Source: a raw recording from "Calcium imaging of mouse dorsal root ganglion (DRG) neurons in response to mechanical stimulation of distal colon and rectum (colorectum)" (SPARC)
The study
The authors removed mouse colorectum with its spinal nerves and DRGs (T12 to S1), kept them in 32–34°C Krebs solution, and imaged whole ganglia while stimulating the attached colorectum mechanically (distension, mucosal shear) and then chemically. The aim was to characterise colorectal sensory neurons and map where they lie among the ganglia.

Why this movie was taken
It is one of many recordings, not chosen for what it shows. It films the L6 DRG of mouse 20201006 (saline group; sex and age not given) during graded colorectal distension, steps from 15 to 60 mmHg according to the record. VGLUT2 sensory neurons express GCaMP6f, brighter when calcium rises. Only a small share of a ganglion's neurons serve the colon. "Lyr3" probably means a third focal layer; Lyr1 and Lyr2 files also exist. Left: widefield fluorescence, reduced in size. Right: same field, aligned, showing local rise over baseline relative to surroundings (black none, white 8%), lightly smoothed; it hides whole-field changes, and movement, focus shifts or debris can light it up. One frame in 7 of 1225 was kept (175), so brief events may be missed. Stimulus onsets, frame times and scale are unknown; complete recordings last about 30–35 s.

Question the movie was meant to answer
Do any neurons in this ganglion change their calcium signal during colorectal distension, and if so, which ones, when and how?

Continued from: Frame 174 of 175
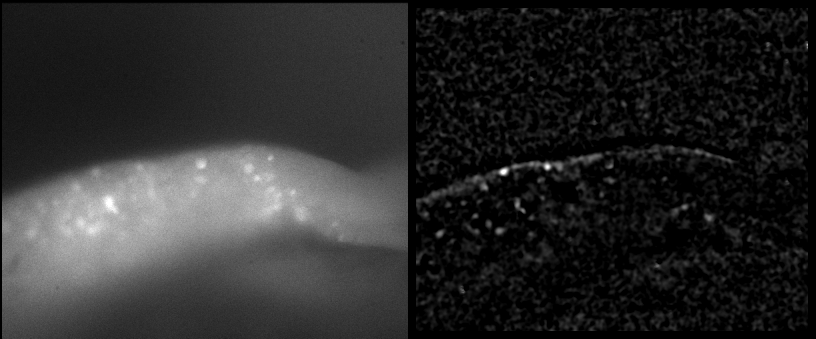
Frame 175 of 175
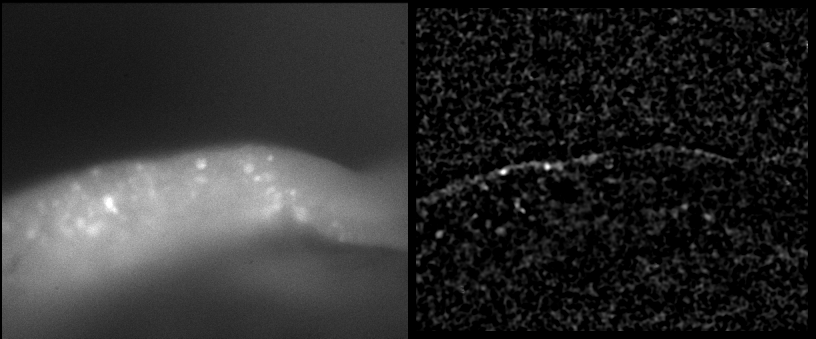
No neuron starts or ends a response in this last step, about 0.2 s if the recording has the usual length. The repeatedly active neuron is close to its starting fluorescence and its partner stays dim. One edge soma weakens slightly while the other and the rim do not, and the grain strengthens outside the ganglion too, so these changes are not neuronal activity.

The movie therefore ends with its one convincing responder almost at rest and no late recruitment. Its four responses, each tied to a displacement of the ganglion and each followed by a fall after the tissue swings back, make it a strong candidate for a distension-sensitive colorectal afferent. The pressure record would settle the timing. A colonic tracer, or distension with the nerve held still, would exclude a neuron excited by the pull itself.

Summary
Colorectal stretch opens mechanically gated channels in afferent endings, and spikes that invade the soma admit calcium and brighten GCaMP6f. Here the ganglion itself supplies a likely clock. It is carried away from its starting position four times, each time further (about 1 : 1.5 : 2.2 : 3.5), over frames 8–31, 40–64, 73–96 and 105–129, with returns of about 8 frames between. Published work with a similar preparation used four 5 s steps of 15, 30, 45 and 60 mmHg (PMC6513768). At about 0.2 s per kept frame the four holds match those steps, and another focal layer of this ganglion moves at the same frames.

One soma in a touching pair in the main cluster follows this pattern. In plain fluorescence it climbs from frame 9 to 34, falls by about half by 39, climbs again from 41, plateaus, and falls from 68. It rises from 75, sags slightly and falls from 100. It stays raised but weaker through the fourth hold, then decays slowly from about 132 almost to its starting level by 175. Its partner starts bright and ends at about half its brightness. Most other somata change only with position and focus.

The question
Largely answered. One neuron convincingly responds. After the first three shifts its calcium rises within about 0.2–0.5 s, and it falls about 0.6 s after those returns. The fourth hold has no clear onset burst, only a sag and partial recovery. If the first shift is the 15 mmHg step, the cell has a low threshold, because it responds below the 20 mmHg usually taken as noxious, and it is slowly adapting. Without a shear test it could be a muscular or a muscular-mucosal afferent. Its partner declines across the recording and shows no response to individual steps, so its link to distension is unknown. The edge somata light up during the returns, together with the rim, and are not responders. Pressure was not recorded, so its timing is inferred from the ganglion's movement. A pull on the nerve or ganglion could also excite the cell directly, and brief or weak responses may be missed.

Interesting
1. The response does not grow with the step. Peak glow is highest around the second hold, slightly lower at the third and lowest at the fourth, even after the tissue returns to better focus. Adaptation, early saturation or failing spike invasion of the soma could explain this. Moderate confidence. Randomise the order of pressures and record spikes from the same neuron.

2. Calcium does not return to its starting level between responses, and it halves in about 1 s after the first but about 2.5 s after the last. Accumulated load or after-discharge could slow it. Moderate confidence. Compare single and repeated steps while recording soma spikes.

3. The partner loses about half its brightness, much of it between frames 104 and 131, while most other somata change by about a tenth or less. It may have been firing and slowed, but a local optical cause remains possible. Its lack of step responses beside an active neighbour argues against strong coupling through glia. Low to moderate confidence. Confocal imaging with colonic tracing, before, during and after distension, would test this.

